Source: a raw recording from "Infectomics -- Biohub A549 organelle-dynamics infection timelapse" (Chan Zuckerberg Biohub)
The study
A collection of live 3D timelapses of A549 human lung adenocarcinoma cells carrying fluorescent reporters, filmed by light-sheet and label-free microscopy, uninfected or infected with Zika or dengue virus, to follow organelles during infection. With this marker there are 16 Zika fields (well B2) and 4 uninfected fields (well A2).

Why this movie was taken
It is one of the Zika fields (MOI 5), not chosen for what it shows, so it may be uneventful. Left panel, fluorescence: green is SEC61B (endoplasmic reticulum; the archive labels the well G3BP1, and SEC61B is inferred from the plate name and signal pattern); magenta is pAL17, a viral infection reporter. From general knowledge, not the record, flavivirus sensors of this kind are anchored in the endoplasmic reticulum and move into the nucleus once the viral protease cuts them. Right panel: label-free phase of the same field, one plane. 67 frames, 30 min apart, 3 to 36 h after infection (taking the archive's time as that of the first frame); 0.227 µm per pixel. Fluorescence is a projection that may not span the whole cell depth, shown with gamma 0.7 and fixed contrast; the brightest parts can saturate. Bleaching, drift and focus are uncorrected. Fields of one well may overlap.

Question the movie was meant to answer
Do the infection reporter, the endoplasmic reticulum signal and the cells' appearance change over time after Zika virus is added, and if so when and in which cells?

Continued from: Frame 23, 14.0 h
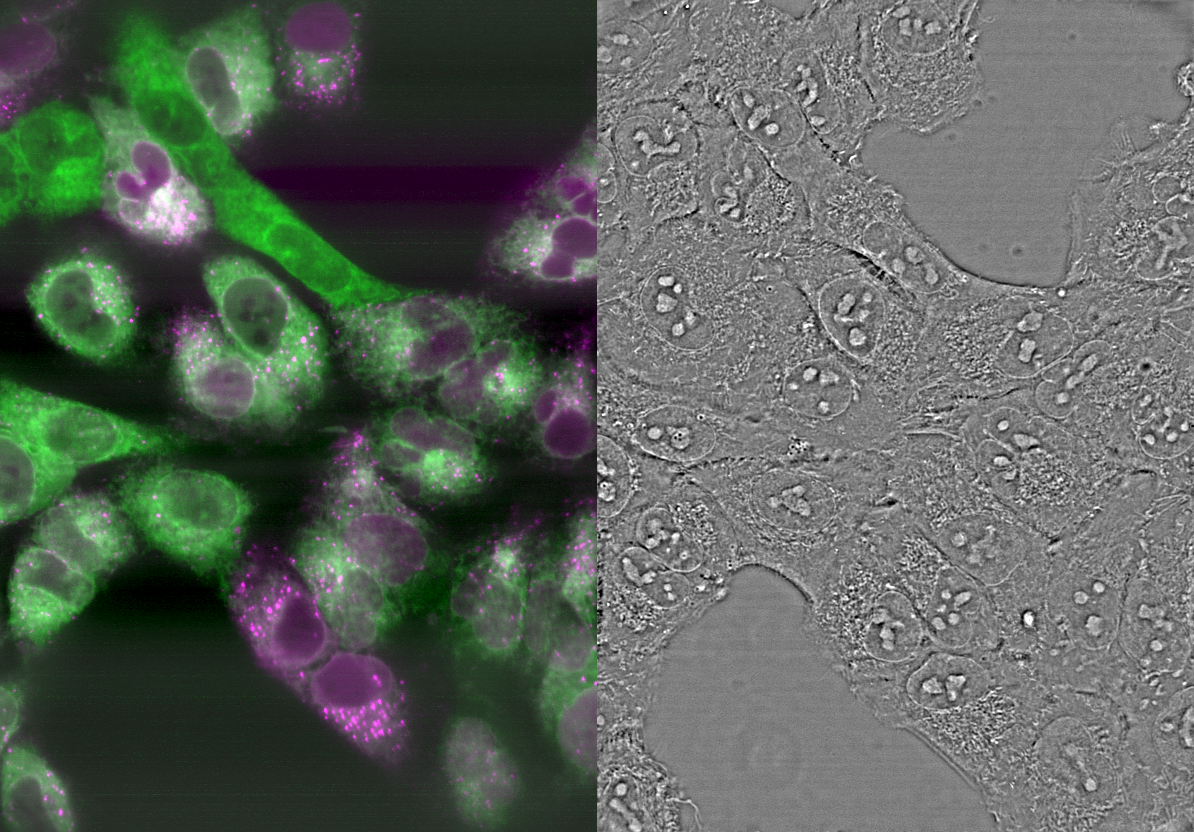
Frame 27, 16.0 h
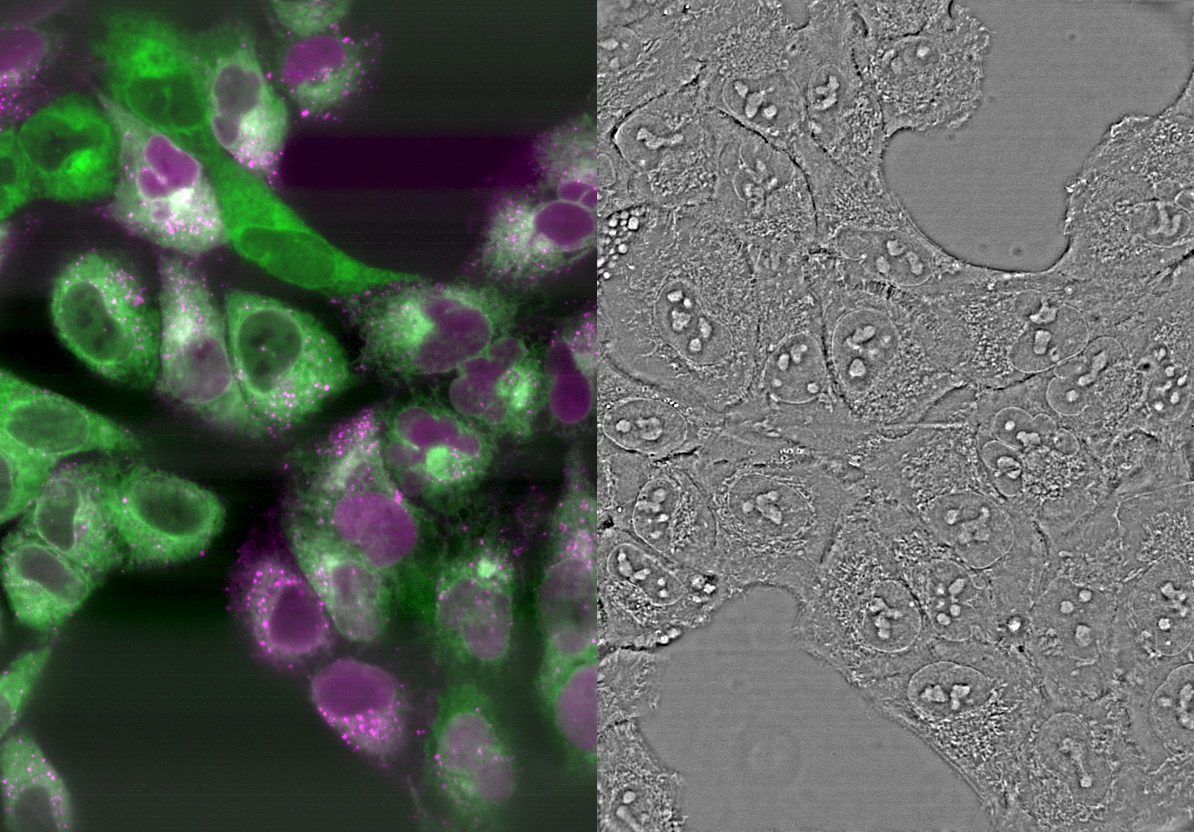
The first credible infection candidates appear among the cells right of centre, where nuclear pAL17 and ER arrangement now change together. The clearest rise is in the single oval nucleus just below the lobed cells: its pAL17 climbs by roughly 40% from 14.0 to 16.0 h. The lowest lobed cell also looks richer, and the upper one changes little. Meanwhile SEC61B stays packed into compact masses beside or within the nuclear indentations. Flaviviruses are known to concentrate host ER into perinuclear replication compartments (PMC10754076), so rising protease cleavage is plausible. Because the large central cells' nuclei stay pAL17-poor, a field-wide brightening is unlikely, but local focus or nuclear flattening could still contribute, so the rise must persist.

Two SEC61B-rich cells at the upper left, which show no pAL17, also form bright perinuclear ER masses. ER gathering can therefore be followed in cells whose reporter is silent.

The motile cell beside the large central cell peels off and stretches between its neighbours without gaining nuclear pAL17. Phase-bright vacuoles or droplets appear at the left edge from 15.5 h, in a cell whose infection state is unknown.

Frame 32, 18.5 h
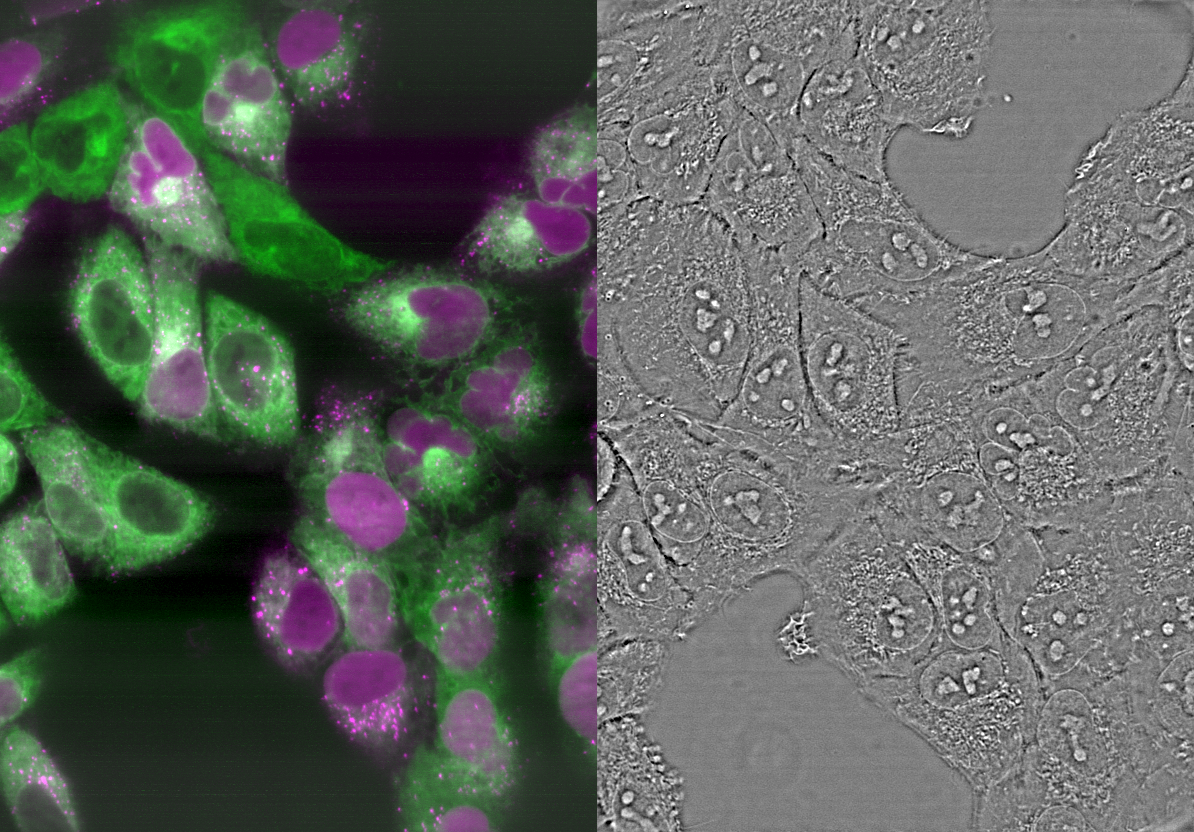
The infection signature now persists and spreads, so the candidates flagged at 16.0 h look much stronger. From 16.0 to 18.5 h nuclear pAL17 roughly doubles in the oval nucleus right of centre and climbs together in the narrow cell between the two large central cells, the upper-left lobed cell, its sister beside the upper gap and a cell beside the lower gap. SEC61B stays packed in the nuclear indentations right of centre, especially in the kidney-shaped upper nucleus. Focus flicker explains so concerted a trend poorly, and nuclei in uninfected fields fade over the same hours.

The upper-left lobed cell gathers its ER into a compact ball against the nucleus between 17.0 and 18.5 h, and a smaller mass forms in its sister. Probably the viral protease is releasing reporter while ER is drawn into perinuclear replication areas, as in other flavivirus infections.

The two large central cells keep dispersed ER and pAL17-poor nuclei although they carry reporter in ER and puncta, so they are probably uninfected or at an earlier stage. A cell cut by the left edge rounds with mitotic ER cisternae at about 18.0 h. Nucleoli and spreading persist in candidate cells, so reorganisation precedes any visible damage.

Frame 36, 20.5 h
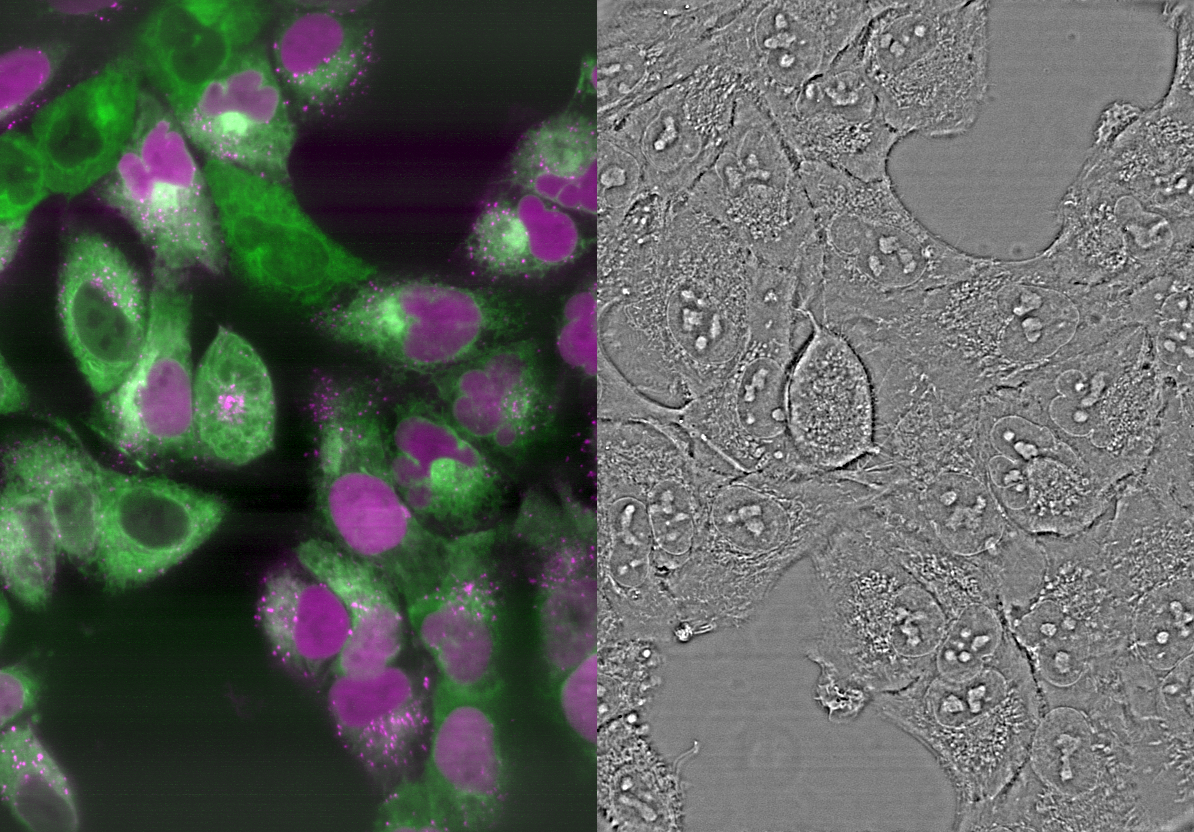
A fourth host cell in full view enters mitosis, and it is one of the large central SEC61B-rich cells whose nuclei stayed pAL17-poor. It draws in its edges from 19.5 h while its nucleus and nucleoli remain visible. Between 20.0 and 20.5 h it contracts and loses both, as its envelope opens. Its pAL17 puncta, already gathered over the nucleus, now form a radiating central cluster, probably endosomes or aggregates carried along the microtubules of an early spindle. SEC61B persists as curved cisternae around it, the mitotic arrangement seen before.

Candidate infected cells stay in interphase and progress. In the cell beside the upper gap, nuclear pAL17 climbs while SEC61B packs into a brighter mass in the nuclear indentation, strengthening its case. The narrow central cell also gains nuclear pAL17, and its dense ER shifts from above its nucleus to the side. The upper-left cell's compact ER ball spreads into a broader mass, so this reorganisation is dynamic. Nucleoli and spreading persist, with no obvious cell death.

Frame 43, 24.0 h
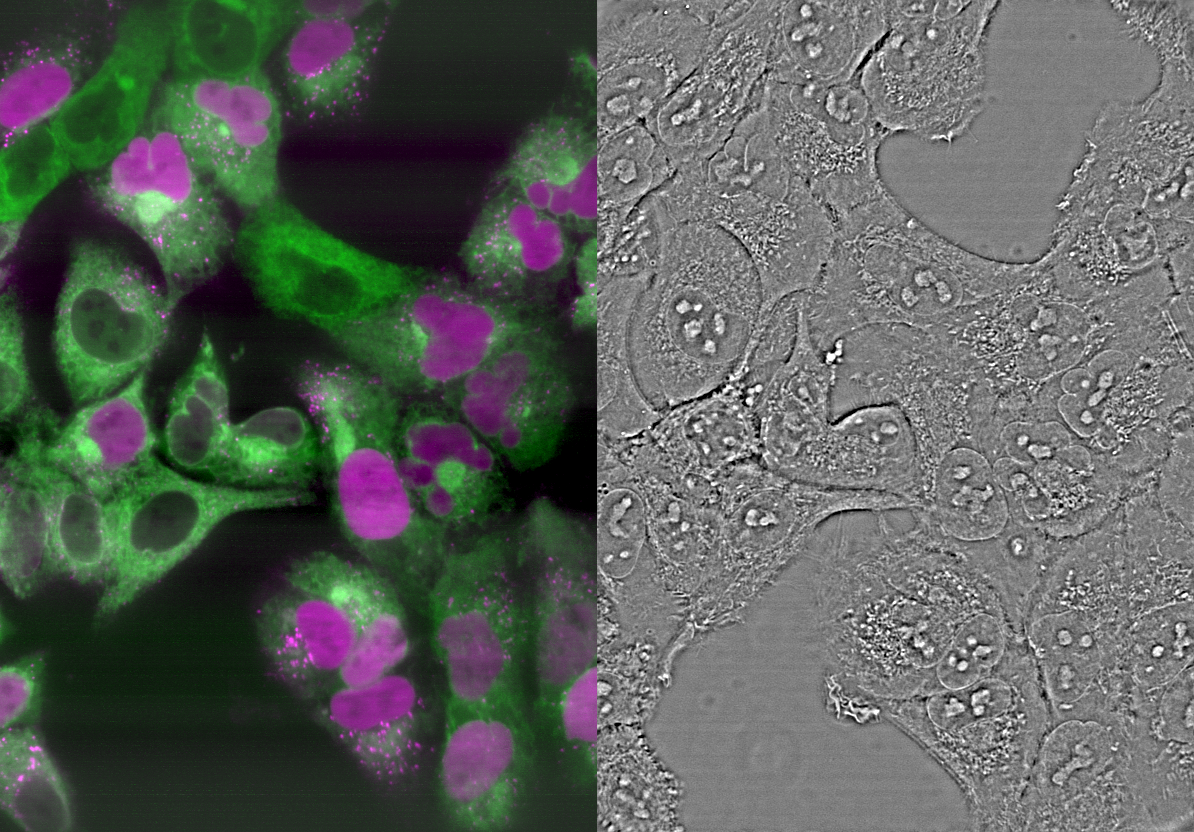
The fourth mitotic host cell separates its chromosomes but has not secured its division. It is round by 21.0 h and has two bodies by 22.5 h, about 2 h after its envelope opened. SEC61B-labelled ER rims their nuclei by 23.0 to 24.0 h, and one daughter's nucleus is split into compartments, suggesting lobing or a segregation error. At 24.0 h a broad ER-filled middle still joins the bodies, so the furrow may be incomplete or reopening. Both nuclei stay pAL17-poor, as expected if the mother had little cleaved reporter to re-import.

Candidate infected cells diverge from this. Right of centre, the kidney-shaped upper nucleus indents deeply as its pAL17 rises, while the lowest lobed cell, multilobed since before the rise, holds its lobes in a ring around a compact ER mass. The oval nucleus stays smooth and pAL17-rich. Perinuclear ER or microtubule forces may deform some nuclei, though lobing in the dividing cell shows it is not specific to infection. The narrow central cell retracts its long upper extension and keeps high nuclear pAL17.

In the cell beside the upper gap the ER mass disperses, yet nuclear pAL17 holds or rises slightly, so the two signals are not locked together.

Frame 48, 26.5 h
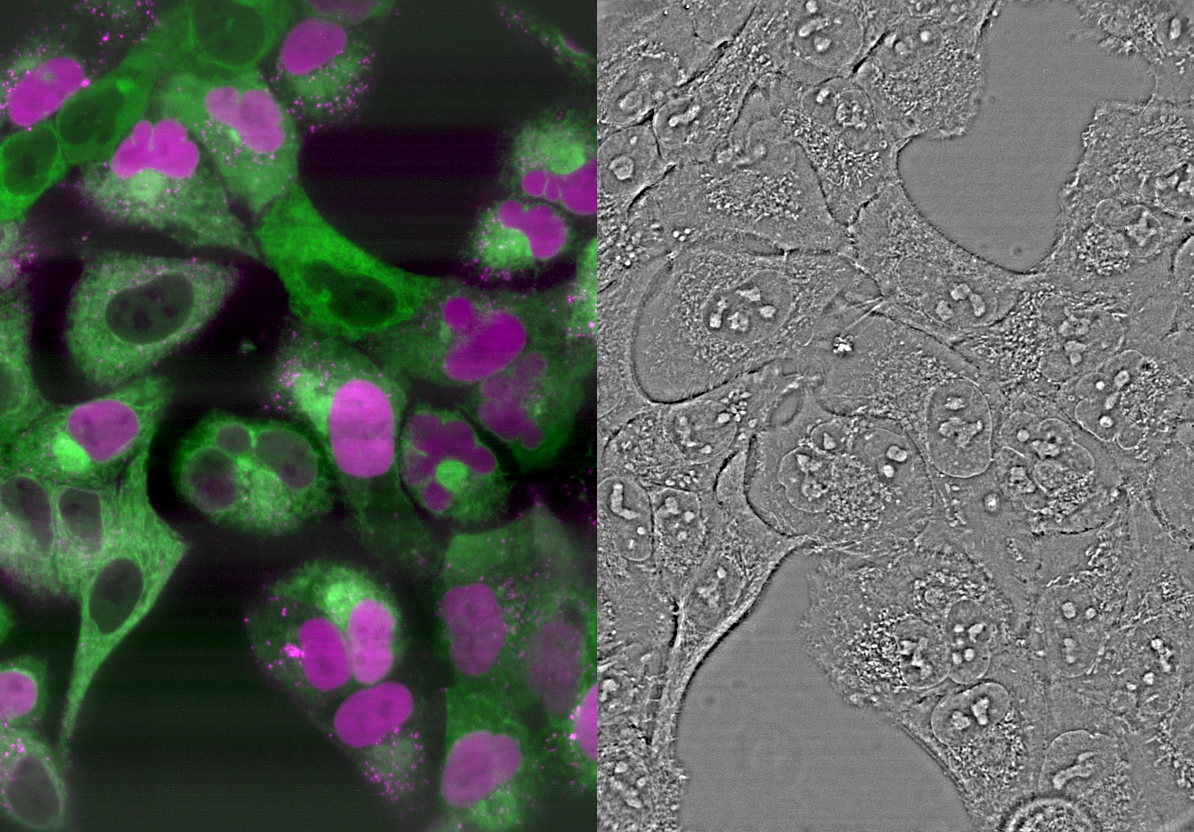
The fourth mitotic cell's daughters rejoin, so its division fails at the last step. The two bodies, broadly joined at their ER-rich middle at 24.0 h, share one outline by 24.5 to 25.0 h, holding two large nuclei and a smaller one around a shared SEC61B mass. An unsevered bridge or furrow probably regressed, leaving a multinucleate cell. Its nuclei, at background at 24.5 h, begin to gain pAL17 by 26.0 to 26.5 h; the cell carries little cytoplasmic reporter, so this is a possible early switch.

The result resembles the ring of lobes around ER right of centre, so earlier failed divisions may explain some such nuclei. Lobed and double nuclei also occur in uninfected fields, but without such compact ER masses, so the masses fit infection better than the lobes do.

The strongest candidate is now the oval-nucleus cell between the two, whose pAL17 climbs well above its 24.0 h level. In the narrow central cell to the left, nuclear pAL17 stays high while a compact perinuclear ER mass brightens. In the upper-left lobed cell the ER mass loosens instead, although nuclear pAL17 remains strong, so the two signals are not tightly coupled.

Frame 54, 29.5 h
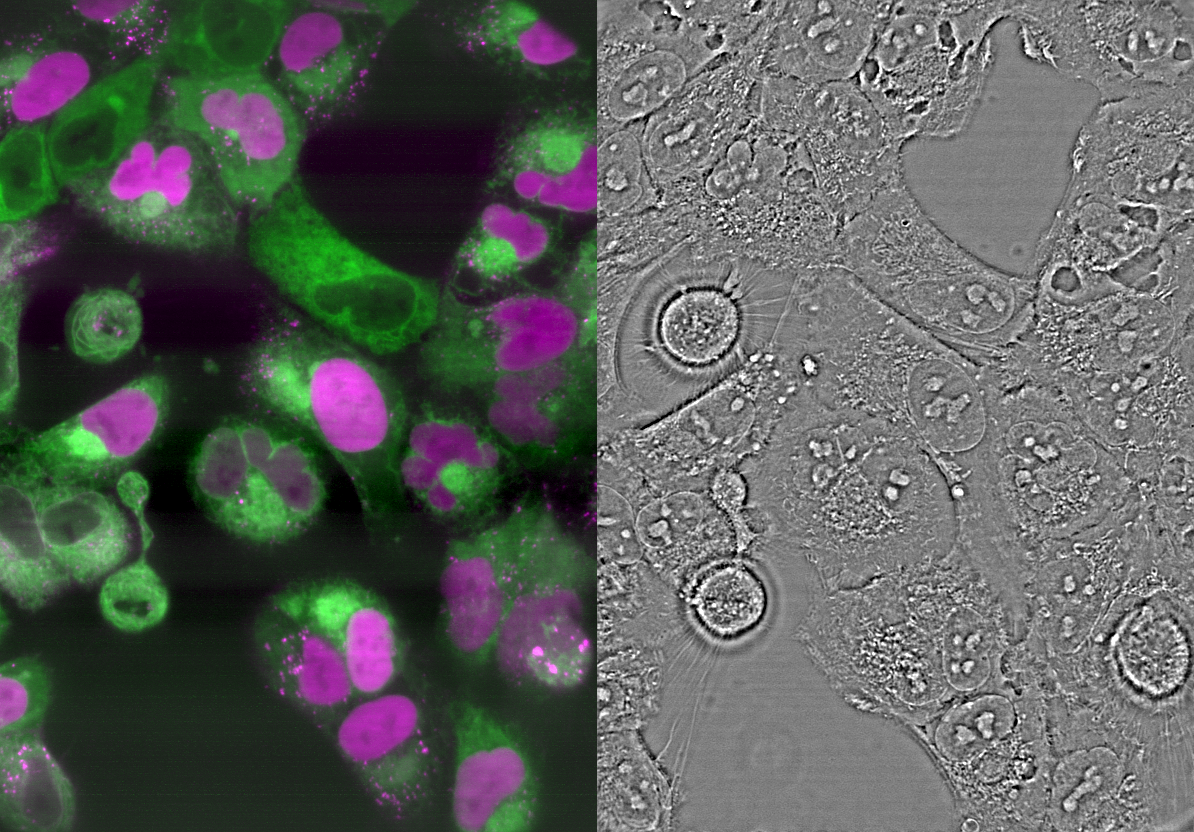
Three more host cells enter mitosis, and one is strongly reporter-positive, so infection as read by pAL17 does not prevent cell-cycle entry. That cell, at the right edge, holds one of the brighter pAL17 nuclei, still rising through 27.5 h; by 28.0 h it has rounded, its nuclear pool has dispersed and bright puncta surround a dark interior. It has not visibly cleaved at 29.5 h. The large SEC61B-rich cell left of centre draws in by 27.0 h. At 27.5 h ER enters its breaking-up nucleus, but it is still one body at 29.5 h, slower than the early divisions; a checkpoint delay is possible, its cause unknown. The spindle-shaped cell rounds last, leaving a thin tether, with SEC61B around a dark bar, probably aligning chromosomes.

A strong candidate near the right edge may show early damage: from 28.0 h dark-bordered spaces appear beside it, and by 29.5 h thin SEC61B strands surround them, while its lobed nucleus stays pAL17-rich beside dense ER. These could be vacuoles, as reported in Zika-infected cells elsewhere, or retraction gaps.

The multinucleate cell stays fused, confirming failed cytokinesis, and its nuclear pAL17 keeps rising.

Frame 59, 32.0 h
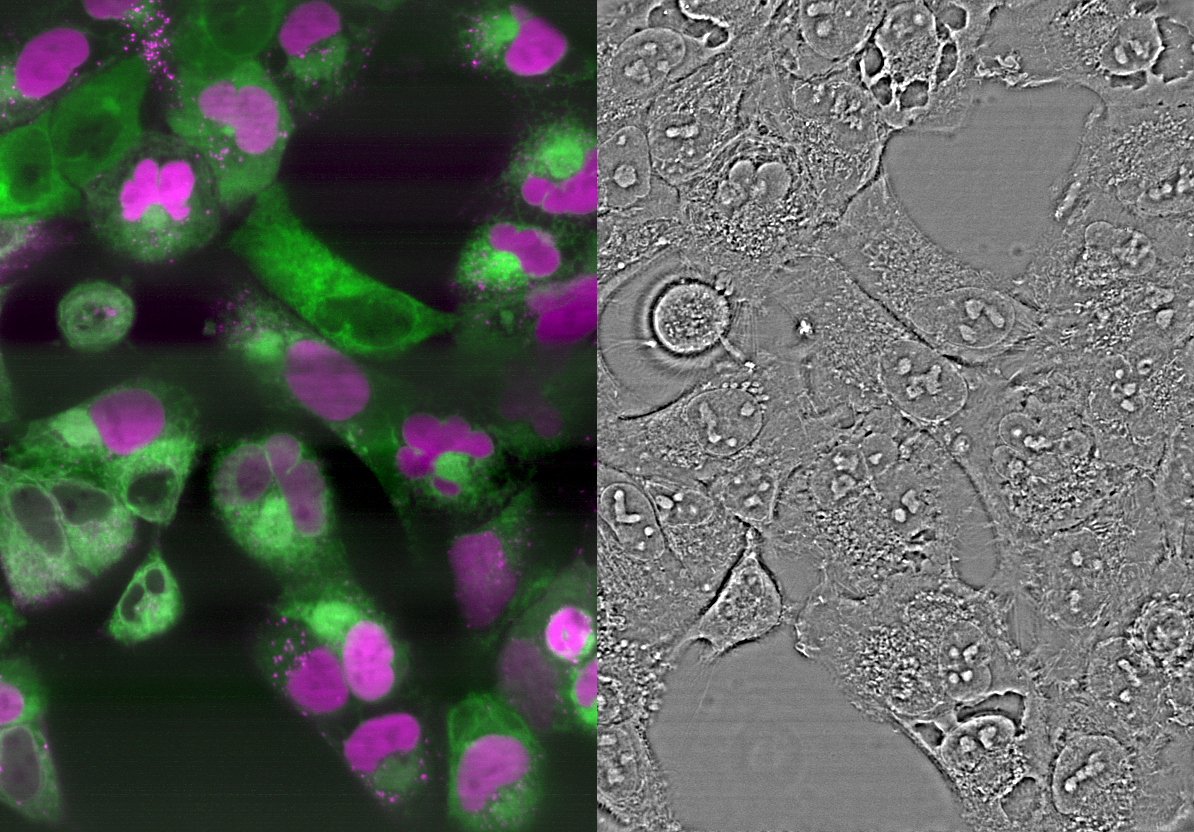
The two late mitoses that finish, one of them in a strongly reporter-positive cell, contrast with a third that stays blocked. The right-edge pAL17-rich cell cleaves at about 30.5 h, some 2.5 h after rounding, and by 31.5 to 32.0 h both daughters hold bright nuclear pAL17. Because the mother's nuclear pool was already large, re-import into two compact nuclei explains this. The spindle-shaped cell also cleaves by 30.5 h. Its upper daughter spreads quickly, while the lower stays round until 31.5 h, then flattens with SEC61B outlining several pAL17-poor compartments, suggesting chromosome missegregation or a lobed nucleus. The large SEC61B-rich cell is still round and uncleaved after about 4.5 h and is slowly shrinking, which strengthens the case for a mitotic delay, though its cause, viral or otherwise, is unknown.

The spaces beside the right-edge candidate close by 30.5 h, so they were more likely reversible gaps between cells than vacuoles. Similar spaces now ring other pAL17-rich cells, at the top beside the upper gap and beside the lower gap, probably as they contract or lose adhesion.

At 32.0 h pAL17 and SEC61B dim together in one band crossing the oval-nucleus cell and the narrow central cell, an illumination effect and not reporter loss.

